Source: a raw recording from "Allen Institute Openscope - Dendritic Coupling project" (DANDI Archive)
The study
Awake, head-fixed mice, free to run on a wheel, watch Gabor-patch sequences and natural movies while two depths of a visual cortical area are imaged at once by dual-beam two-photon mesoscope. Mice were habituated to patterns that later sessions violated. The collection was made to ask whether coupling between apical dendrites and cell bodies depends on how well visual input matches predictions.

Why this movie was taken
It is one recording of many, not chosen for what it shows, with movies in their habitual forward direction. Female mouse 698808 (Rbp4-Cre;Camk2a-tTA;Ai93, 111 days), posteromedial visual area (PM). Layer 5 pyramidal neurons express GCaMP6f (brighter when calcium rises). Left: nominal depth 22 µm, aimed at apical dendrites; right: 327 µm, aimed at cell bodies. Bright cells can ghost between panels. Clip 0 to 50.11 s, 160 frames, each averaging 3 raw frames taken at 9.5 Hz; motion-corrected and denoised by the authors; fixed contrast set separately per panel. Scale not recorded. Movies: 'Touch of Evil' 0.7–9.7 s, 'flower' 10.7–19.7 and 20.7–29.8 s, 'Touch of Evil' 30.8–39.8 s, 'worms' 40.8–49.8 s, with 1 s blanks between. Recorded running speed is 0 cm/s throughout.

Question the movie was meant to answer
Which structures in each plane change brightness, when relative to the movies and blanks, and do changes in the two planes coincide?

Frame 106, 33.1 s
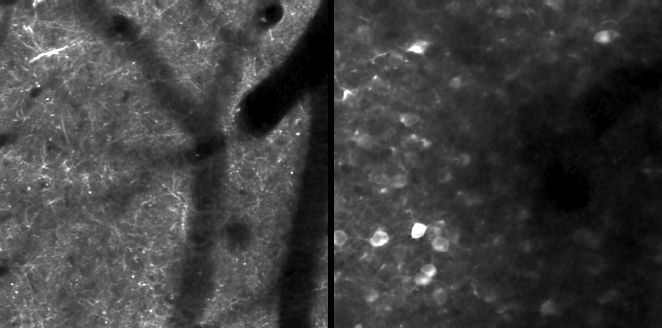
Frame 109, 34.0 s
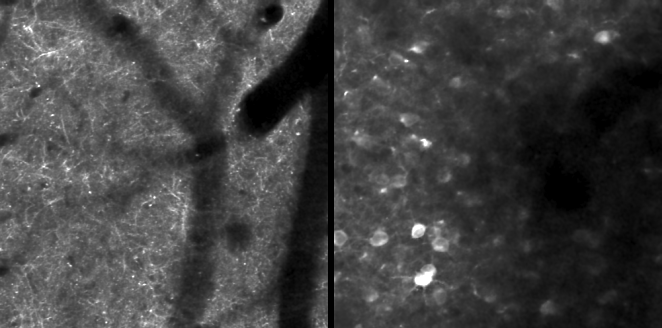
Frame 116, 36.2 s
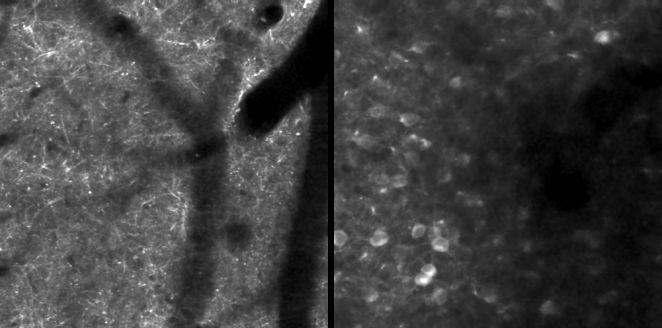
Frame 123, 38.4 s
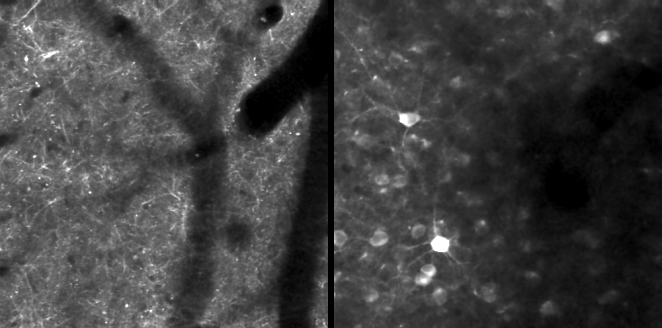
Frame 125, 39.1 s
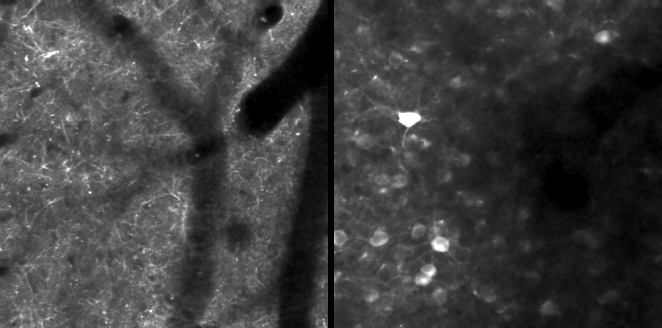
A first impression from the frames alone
One thick tuft branch lights with two different somata, possibly once without its own soma. Seen: the thick segment flashes at 33.1 s when the upper soma is bright and the second upper soma is dim. A thick branch along the same line lights again at 38.4–39.1 s with the saturated second upper soma. The summary reports that the 38.8 s pairing recurs in another session. Inference: if the branch belongs to the second upper neuron, the 33.1 s flash is tuft calcium without a somatic burst, the uncoupled event this study looks for. Otherwise two branches overlap along one line.

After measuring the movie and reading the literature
Two neighbouring dendrites, not one shared branch
Two flashes, 5.7 seconds apart, that looked like one dendrite branch firing with two different cells come from two separate branches that run up to 4 pixels apart and touch in the middle, each lit while a different cell body was active, so they do not show a dendrite firing without its own cell.

First, what could not be tested: the decisive full-rate, whole-session comparison was unavailable, and no branch could be traced to a soma. The result rests on two events in one clip, plus partial repeats in one of two other sessions of the same mouse.

The claim was that one thick tuft branch lights first with one cell body and then with another, so that its first flash might lack its own soma. Both flashes are real, but they are separable branches in 2 of 2 events. At 33.1 s a thin continuous process lights; at 38.4-39.1 s a differently shaped one lights beside it, with a detached spot. Centre lines are up to 4 pixels apart and meet near x=56-58 and x=66. Tissue shift was at most 0.05 pixel, and overlap is 0.16 against 0.36-0.63 between frames of one event. Templates from neighbouring frames fit their own event and almost nothing of the other; NMF separates them in 35 of 35 runs with four or more components, though in 0 of 10 with two or three.

Crosstalk predicts at most about 150 units from the deep process, against more than 1150 seen. Ghosting the other way may contribute to the deep process.

The second branch probably belongs to the second soma: branch and spot recur in another session with that cell's largest burst, while the first branch's distinctive left part stays dark. Against this, it lit in only 2 of 6 of that cell's events, though those were the largest. Failure of weaker somatic events to reach the tuft is published (PMC6974354), but two positives cannot establish a threshold here.

The first branch's owner is unknown. The upper soma is adjacent and the branch glows weakly with it at 103-105, but the branch lit clearly in 1 of 6 of its bouts, and its right part lit once with that soma silent. A cell near the left edge follows it in 2 of 4 events. No uncoupled event is supported, and none is strictly excluded.

Processing: three-frame averaging (0.32 s) hides event order and very brief somatic signals; denoising and shrinking could blur or merge close branches, and clipping flattens them. These favour one merged footprint rather than two offset ones, and the repeat in a separately processed session speaks against an artefact (inference). The 50 s excerpt explains why ownership stays open.

The nearest opened paper, PMC6974354, already shows branches of different layer 5 neurons in one field as nearly uncorrelated (0.13 against 0.96 within a neuron). What remains is only this example. The record does not report it, and no paper on the dandiset was found.

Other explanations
1. One S2 branch lit without S2 at 33.1 s (first reader). For: about 40 shared pixels; at S2's burst in rec_15985739 the A template also scores 0.37-0.43 and the A pixels rise about 200-280. Against: that score comes from the shared and adjacent stretch: B scores 0.59-0.66 there and A's left part is near baseline; in the main clip A and B do not mix and S2's spot is silent at 33.1 s. About 2%.
2. One neuron, two adjacent branches lighting separately. For: not excluded by position. Against: different co-active soma each time; published branch-specific events are rare and limited to the smallest amplitudes (PMC6974354). About 3%.
3. The 33.1 s shallow segment is a ghost of the deep S1 process. For: a deep process runs nearly alongside. Against: somatic ghosts are 3-10% by regression and 4-19% at single peaks, about 150 units at most from an 800-unit process, while the segment exceeds 1150; the brighter S1 soma leaves only +75. Below 2%.
4. The deep process at 106 is a ghost of the shallow branch. For: it brightens more than S1 does at 106; excess under A is 8-13% of the shallow signal, above the 1-4% at most other shallow segments. Against: the process is already visible at frame 104 with A weak, and best alignment is 4 px off. A partial contribution stays open; it does not affect the two-branch result.
5. Tissue motion: at most 0.05 px. Rejected.
6. Processing: see full report.

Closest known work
Nearest: PMC6974354 (opened, passages). Same: soma and tuft calcium in layer 5 visual neurons of awake mice. Sibling branches correlate at 0.96 while a branch of another neuron in the same field correlates at 0.13, the situation that best matches this movie; about 40% of somatic events fail to reach the tuft; 1.4% of tuft events lack a somatic event. Differs: ownership known there, V1, semi-simultaneous planes; here dense labelling, area PM, ownership unknown. Left as new: only this particular pair of branches, not a new phenomenon.
PMC10860604 (opened, passages): same programme, Gabor violations; not the same neurons in paired planes.
PMC10192216 (not opened; search result): dataset paper of the earlier project.
Beaulieu-Laroche et al. 2019 (not opened; as quoted in PMC6974354): 83.9% of dendritic signal paired with somatic events, 73.4% the other way.

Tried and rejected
Full-rate, whole-session footprint comparison (the first reader's test): not possible, only 3-frame averages of a 50 s excerpt were available. NMF with 2-3 components: merges the two events (0 of 10 runs separate). Free-shift template matching across sessions: ambiguous, since A and B both match S2's burst when shifted freely (0.60 and 0.68); replaced by matching at the locally measured shift (-8,1), where B leads but A's score depends on 1 px (A coefficient 0.15-0.38, B 0.35-0.63; at (-7,1) they are nearly equal). Owner of A from deep-plane correlation: several cells rise together at 106 and the null is high. Owner of A from rec_15985739 frame 148: (12,90) active and S1 silent, but S2 was also still decaying from its 144-147 event, and wider shallow maps do not match (0.005). Wide-map matching is weak even for the accepted B pair (0.16 at best). Scaled subtraction of frame 9 for ghosting: residual is 4-5 px off A, not decisive.

